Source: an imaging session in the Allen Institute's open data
# Of eight pictures, one keeps half the inhibitory cells in a patch of visual cortex most active

A mouse watched eight photographs flash on and off for an hour while 456 inhibitory neurons were recorded in its primary visual cortex. More than half of these cells were most active during the same photograph. Their activity hardly pulsed with it. It climbed over several seconds, stayed high through the gaps between flashes, and sank when another picture took over.

The last seconds of the recording offer a clue. When the pictures stopped altogether, the same cells rose higher still. Their apparent favourite may be the picture that suppresses them least, although they were also low before any picture had been shown.

## The circuit and the experiment

Other work has established that cortical inhibitory neurons inhibit one another as well as excitatory cells. Parvalbumin cells act near the cell bodies of excitatory neurons, and somatostatin cells act on their dendrites. VIP cells, common in the upper layers, trade inhibition with somatostatin cells. Layer 1, at the surface, holds further types, including those marked by the gene NDNF. An inhibitory cell can therefore become active either because it is excited or because another inhibitory cell has gone quiet.

In this 16-week-old female mouse, inhibitory neurons of all classes were targeted with the calcium indicator jGCaMP8s. Their types are unknown, so every type name attached to them below is a guess. They lay in a column 400 µm wide, imaged about nine times a second at eight depths from 36 to 318 µm, roughly layer 1 to the bottom of layer 2/3. Activity is given as ΔF/F, the percentage by which a cell's fluorescence exceeds its baseline.

The mouse was in the first stage of training that uses natural pictures. One picture flashed for a quarter of a second every three quarters of a second, typically twelve times in a row, and was then replaced. Licking after a replacement earned water. The pictures are called here by their catalogue numbers; their content was not available.

For about 34 minutes the mouse worked, reporting 108 of 150 changes (72%) and licking after only 6% of repeats. It then all but quit, reporting 5 of 135, although water was still on offer. It ran for 77% of the hour and kept running after it quit. The session thus shows the same cells under the same pictures with and without engagement in the task.

## 1. Most cells share a best picture

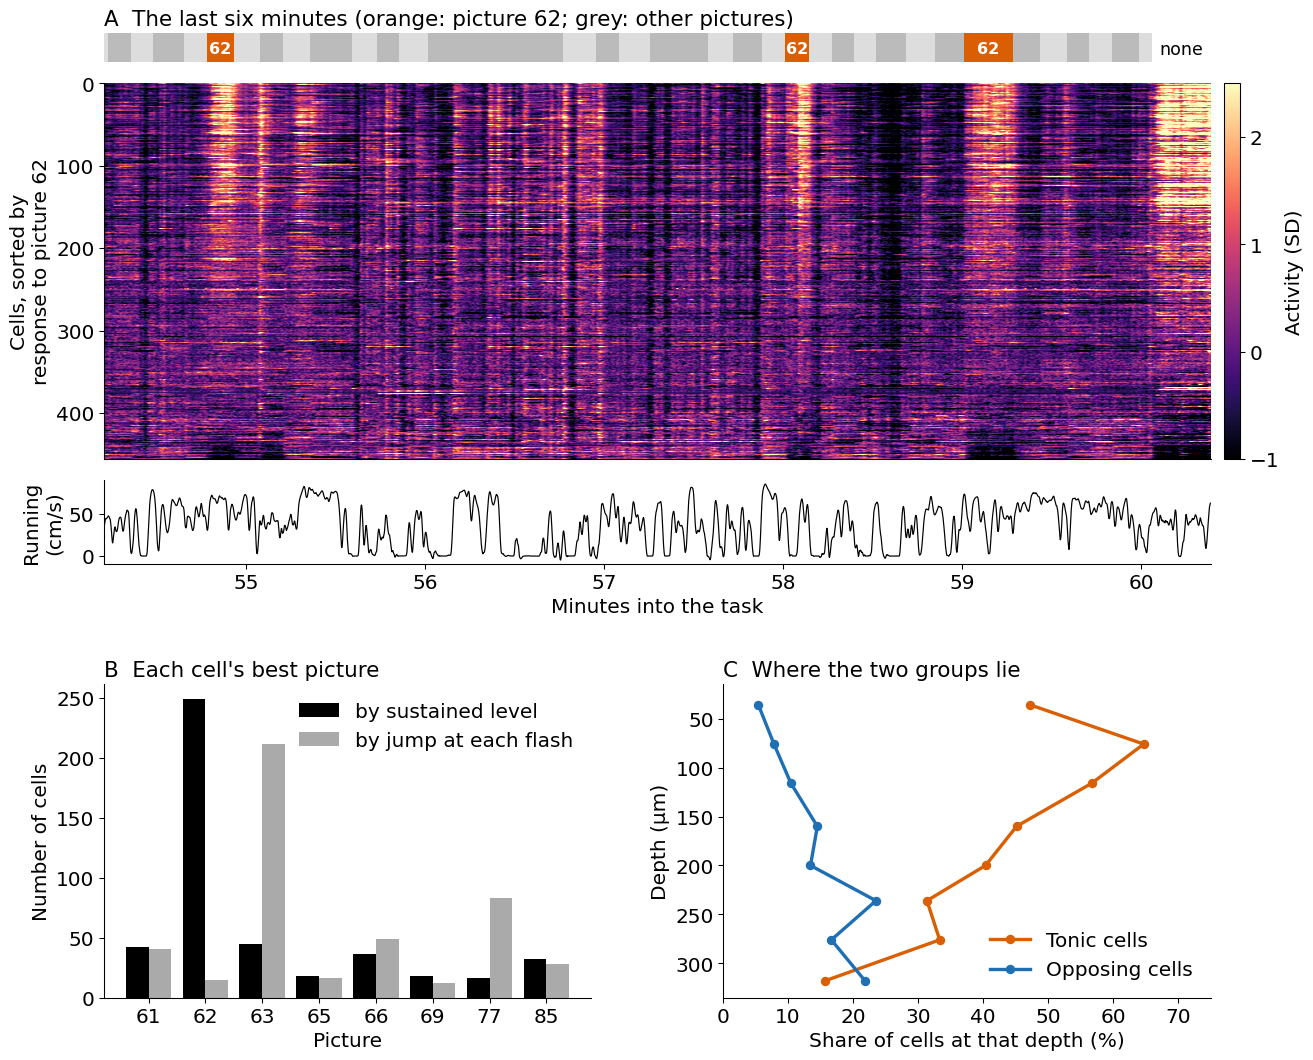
*Activity of all cells at the end of the session (A), their best pictures by two measures (B), and the depths of the two groups described below (C). SD is each cell's own standard deviation.*

Once a picture had repeated a few times, 249 of the 456 cells (55%) held a higher level under picture 62 than under any other. The runner-up had 45. Cells that fluctuate together also agree by chance: with the pictures reassigned at random, the leader typically took about 150 cells, and matched picture 62 about once in forty tries. The size of the effect is stronger evidence. The population averaged 28% ΔF/F under picture 62 and 16% under the others, a larger difference than chance reassignment ever produced. The preference was stable: 215 cells chose picture 62 independently in both halves of its 37 appearances.

Running and the task do not explain it. The mouse ran no faster under this picture (35 against 39 cm/s). The picture was best for 235 cells during fast running and 280 during stillness, and for 215 while the mouse worked and 255 after it quit. The cells it raised most were not particularly those that running raised most (correlation 0.16), which argues against general arousal, although the pupil was not measured. The surrounding mesh of axons and dendrites shared the preference, but 220 cells kept it when that glow was subtracted in full.

The sustained level and the response to each flash tell different stories. Judged by the jump at each repeated flash, only 15 cells preferred picture 62, whereas 212 preferred picture 63. Yet the population's firing, estimated from its fluorescence, was about equally high during the flashes of these two pictures. What set picture 62 apart was that firing stayed high in the gaps. One reading is that the jump reflects excitation arriving with the flash, while the level reflects the balance the local network settles into.

## 2. Upper cells climb while a deeper minority falls

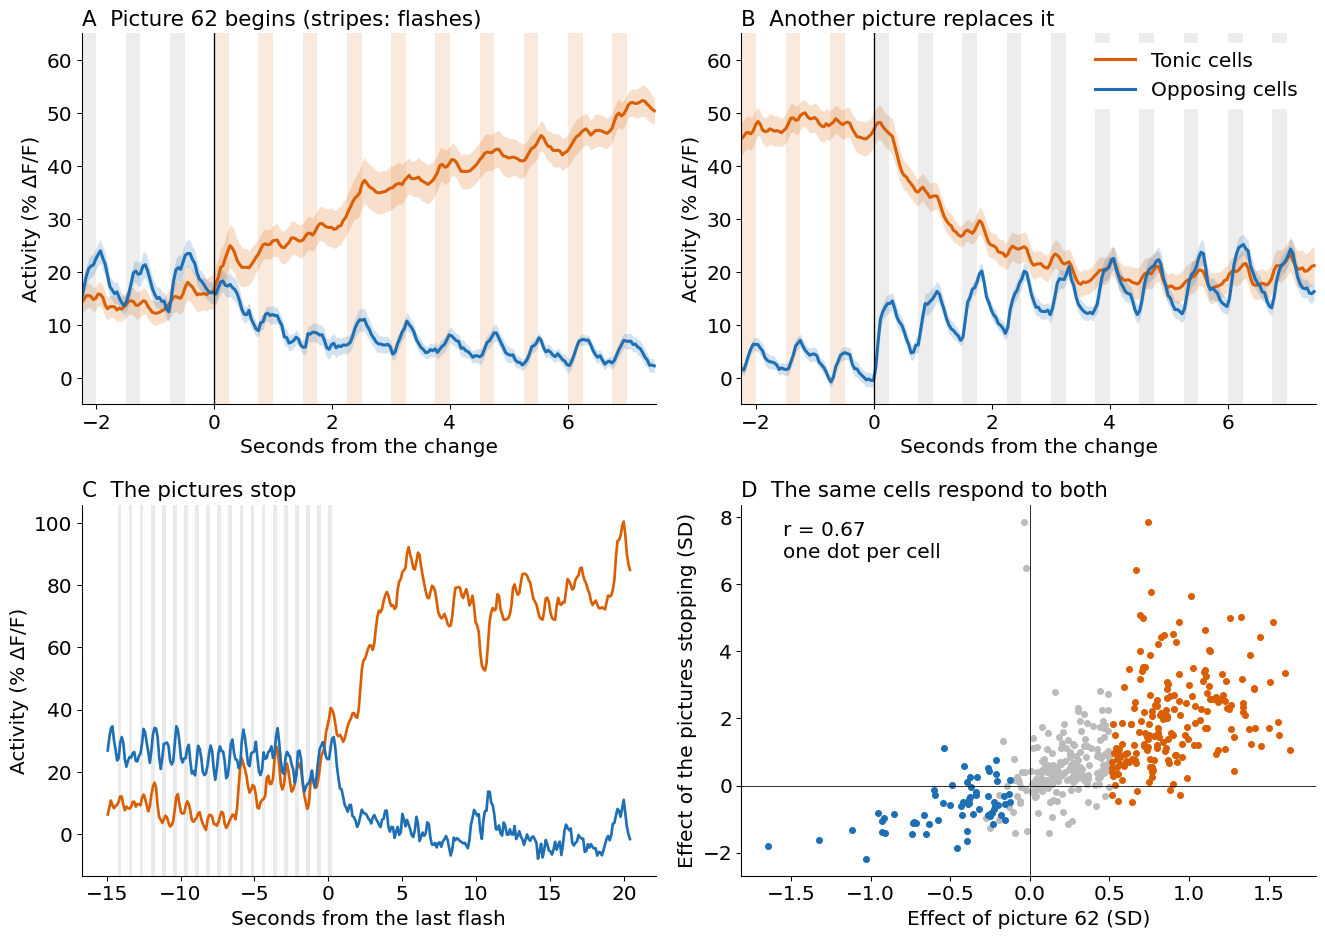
*The two groups at 20 changes into picture 62 (A) and 20 out of it (B), after the mouse had quit, and at the end of the session (C, D). Bands show standard errors.*

Picture 62 raised 190 cells (42%) by more than half of their own standard deviation. Call these the tonic cells. They averaged 44% ΔF/F under it and 18% under the other pictures. Another 65 cells (14%), the opposing cells, were reliably lower under it, at 5% against 20%, though only about a third of them moved by half a standard deviation. Both effects held on appearances that played no part in choosing the cells. The groups are the two ends of a continuum.

They were mixed at every depth, but in changing proportions. Tonic cells made up 56% of the cells in the top three planes, peaked at 65% at 76 µm, and fell to 16% at 318 µm. Opposing cells rose from 8% in the top three planes to 21% in the bottom three, and outnumbered tonic cells only in the deepest. They also followed the flashes about twice as strongly as tonic cells did. Under picture 62, the tonic cells rippled by only about 3 points of ΔF/F on their plateau of 44.

Tonic fluorescence built up with a time constant of about 3 seconds (95% interval roughly 2 to 6) and subsided with one of about 1.3 seconds. Part of this slowness belongs to calcium and its indicator. Estimated firing made about half of its rise within the first flash cycle, completed it over the next few, and dropped back within one cycle of the picture's replacement. The opposing cells' estimated firing halved at the first flash of picture 62. The circuit probably begins to switch in under a second, and the recording cannot say which group moves first.

## 3. The same cells rise further when the pictures stop

After the last flash the recording ran on for 20 seconds, presumably with an empty screen. Within about five seconds the tonic cells had climbed to a plateau averaging 76% ΔF/F. Their highest average over an equally long stretch of the preceding hour was 51%. Of the 190, 184 exceeded their level under the seven ordinary pictures, and 154 exceeded their level under picture 62. The opposing cells fell to baseline. Running was unremarkable, at 36 cm/s.

Across all cells, the effect of picture 62 predicted the effect of the pictures ending, with a correlation of 0.67. No other picture exceeded 0.13. Picture 62 thus moved the circuit part of the way towards the state it reached when the flashes ceased.

Known circuitry offers an explanation. In visual cortex, somatostatin cells favour high contrast, while VIP cells favour low contrast and are suppressed by strong stimuli (Millman and colleagues, eLife, 2020). In this same task, familiar pictures suppress VIP cells, whose activity ramps up when a flash is left out, whereas novel pictures excite them (Garrett and colleagues, eLife, 2020). How familiar this mouse was with its pictures is unknown. In auditory cortex, somatostatin cells strongly inhibit layer 1 NDNF cells, and blocking their output reverses the suppression of those cells by loud sounds (Abs and colleagues, Neuron, 2018).

My guess is that the opposing cells include somatostatin cells, and the tonic cells include VIP and layer 1 cells. Most pictures would drive the first group enough to hold the second down. Picture 62, perhaps because it has little contrast in the part of the scene this column views, would let them go. If so, a neighbouring column could have a different best picture.

Several observations limit this reading:

- The pictures ended only once. In the 19 seconds before the first flash of the day the tonic cells were low, at 9%, although the mouse was running and the opposing cells were at their quietest. Absence of pictures is therefore not sufficient. Recent stimulation or a violated expectation may matter, or the screen may have differed.
- With picture and running accounted for, tonic and opposing cells fluctuated weakly together (mean pair correlation +0.09). Direct inhibition alone would push them apart.
- Across the other seven pictures the groups tended to move oppositely, but not reliably (correlation −0.62, p = 0.14).
- Picture 62 was far from invisible. Its first flash excited the tonic cells, and the working mouse reported 14 of its 16 arrivals.

## 4. Almost every cell dips when the mouse stops, most deeply when it drinks

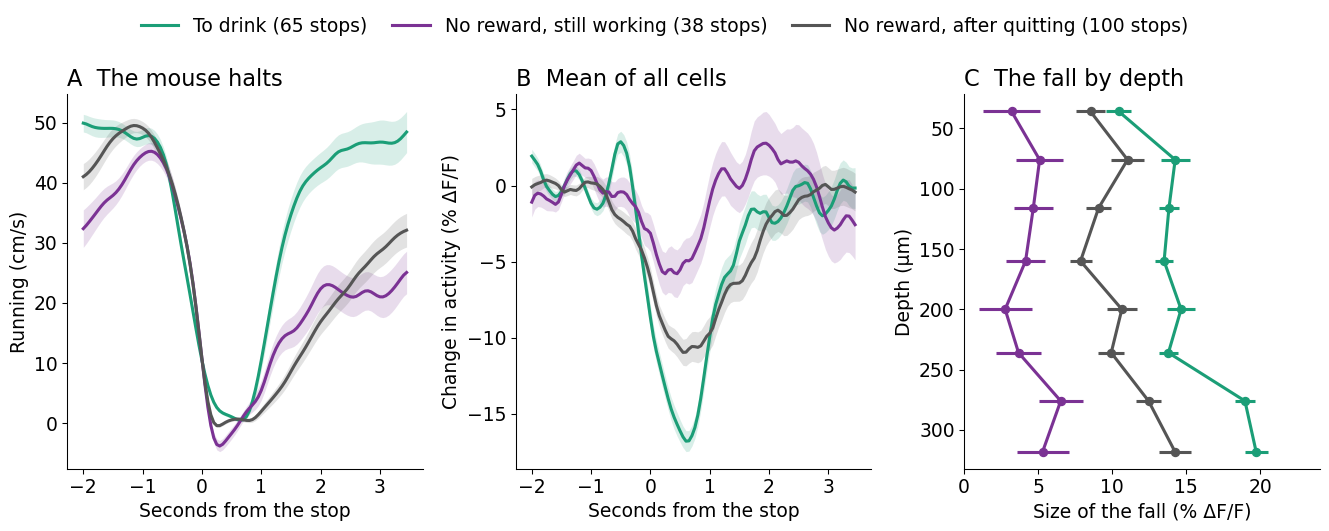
*Running (A) and activity (B, C) around sharp halts from fast running. Unrewarded stops of the working mouse include some with licks; those after it quit had none. Bands and bars show standard errors across stops.*

To collect water, the mouse braked from about 45 cm/s to a standstill and set off again within roughly two seconds. During 65 such stops 427 cells (94%) lost activity, and hardly any gained it. The mean fall was about 15 points of ΔF/F, growing from 10 in the top plane to 20 in the deepest. Tonic and opposing cells, which the pictures pulled apart, fell together.

A dip needs no reward. After the mouse had quit, 100 equally sharp halts with no licking lowered more than 90% of the cells, by about 10 points on average. But while it was still working, 38 unrewarded halts gave a fall of only 4.5 points, about the same with licks as without. Those halts followed slower running and often ended in a backward step, so they are an imperfect match for drinking. The cells' dependence on running speed away from rewards predicts about three quarters of the drinking dip. Stopping therefore accounts for somewhere between a third and three quarters of it. The rest may come from the reward, the act of drinking or the change of picture that preceded it.

Running is known to raise activity in VIP, somatostatin and parvalbumin cells alike during visual stimulation (Pakan and colleagues, eLife, 2016). The shared part of the dip is probably the rapid withdrawal of that common drive. A shift of focus could contribute, since the surrounding tissue dimmed too. But a shift should brighten some cells as it dims others, and about 90% still fell during drinking with the surrounding glow fully subtracted. In a mouse that runs this much, an apparent suppression by reward is partly a response to stopping.

## 5. The cells register changes that the mouse ignores

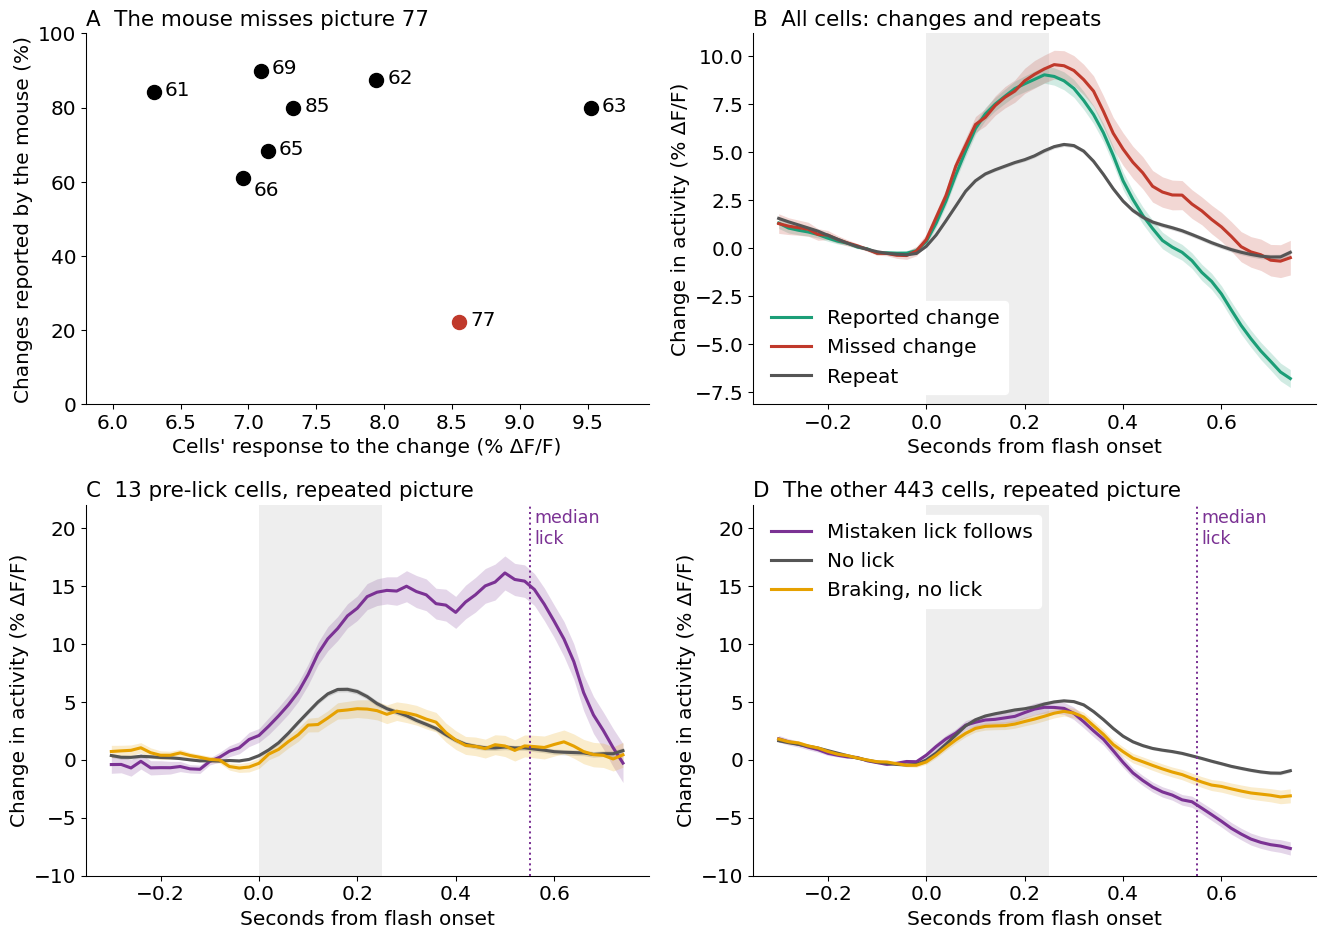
*Responses and behaviour while the mouse was working. Grey shading marks the flash. Panels C and D belong to the next finding; C shows the same mistakes on which its cells were chosen.*

As expected from adaptation, a new picture evoked a larger jump than a repeated one: 7.6 against 4.3 points while the mouse worked. Over the session, 230 cells responded reliably more to changes and 8 less. The advantage survived the mouse's quitting, at 5.6 against 3.5.

The average size of this response did not determine the report. While the mouse worked, reported changes evoked 7.4 points and missed changes 7.8. The clearest case was picture 77. The mouse reported only 4 of its 18 arrivals (22%), against 104 of 132 (79%) for the other pictures. Yet picture 77 evoked the second largest change response of the eight, and the pattern across cells identified it correctly on 12 of the 14 misses.

The information was therefore present in this column's inhibitory cells when the mouse failed to act. The failure may lie in how later areas read it, though the excitatory cells that carry the signal onward were not recorded. One guess is that a mouse still in training responds to particular features and has not fully learned the rule that any change counts.

## 6. A few cells rise before the lick

Sometimes the working mouse licked after a picture that had not changed. These mistakes separate the action from the visual change. Thirteen cells (3%) were more active 0.15 to 0.3 seconds after such flashes, well before the tongue reached the spout at a median of 0.55 seconds. Twelve of the thirteen lay at 160 µm or deeper. The count is rough: it ranged from 2 to 18 with the flashes and baseline compared, and up to 19 other cells were reliably less active.

The thirteen rose by 13.5 points before 65 mistaken licks, and by 5.1 after flashes that drew no lick. Cells chosen on half of the mistakes showed a somewhat smaller contrast on the other half, about 11 against 5. The remaining cells showed no such increase on average. The rise had already begun as the flash came on, so part of it may be anticipation. The mouse slowed before licking, but equally hard braking without a lick gave only 4.1 points.

These cells also seemed to follow the animal's engagement, which here cannot be separated from time and satiety. After the mouse quit, their response to ordinary repeats during running fell from 5.1 to 0.8 points, while that of the other cells fell only from 4.6 to 3.4. They rose more before reported changes than missed ones as well (17 against 10), although in those trials the difference could not be separated from braking.

They may receive input from frontal or motor areas that marks a flash as worth acting on. They could equally reflect face movements that precede the lick. Nothing here shows that they cause the choice: the mouse's own slowing already distinguished reports from misses about as well as the whole recorded population did.

## 7. Hardly any cell is indifferent, and neighbours are barely special

The flash rhythm was detectable in 452 of the 456 cells, and in 426 with the surrounding glow fully subtracted. The working mouse also slowed slightly at each flash, but about 90% of cells kept the rhythm after it quit and this habit faded. Sustained activity differed between pictures in 448. No cell failed both tests, although cells too quiet or dim to be seen would not have been counted.

Detectable often meant small. The pictures predicted 13% of the median cell's variation from one flash cycle to the next, and running and licking predicted 8%. In 56 cells (12%) the pictures predicted less than 2%. These cells were dimmer than the rest but followed behaviour about as well. Together, the population's activity in the gap between flashes identified the repeating picture 99% of the time, helped by lingering calcium.

With pictures and behaviour accounted for, cells still fluctuated together, and distance made little difference. Within a plane, pairs 15 to 50 µm apart had a correlation of 0.23, and pairs more than 300 µm apart 0.19. Similarity of picture preference was nearly flat over the same range, 0.27 against 0.26. Depth mattered somewhat more: shared fluctuation fell from 0.21 within a plane to about 0.14 between the top and bottom planes. Tonic cells were the most tightly coupled, at 0.33, and were scattered across the whole field.

This fits inhibitory cells that pool input from many excitatory neurons and share modulatory input over hundreds of micrometres. Such pooling would also explain how so many cells come to agree on one picture.

## What this session adds

In this one column of one mouse, inhibition moved in two ways. Stopping, above all to drink, lowered nearly all the cells together. Picture identity shifted activity between a large group concentrated near the surface and a smaller one more common at depth, whether or not the mouse was doing the task. That this shift is a release from somatostatin inhibition remains a hypothesis. It predicts that the opposing cells will prove rich in somatostatin, and that lowering the contrast of any of the other pictures will raise the tonic cells as picture 62 did.

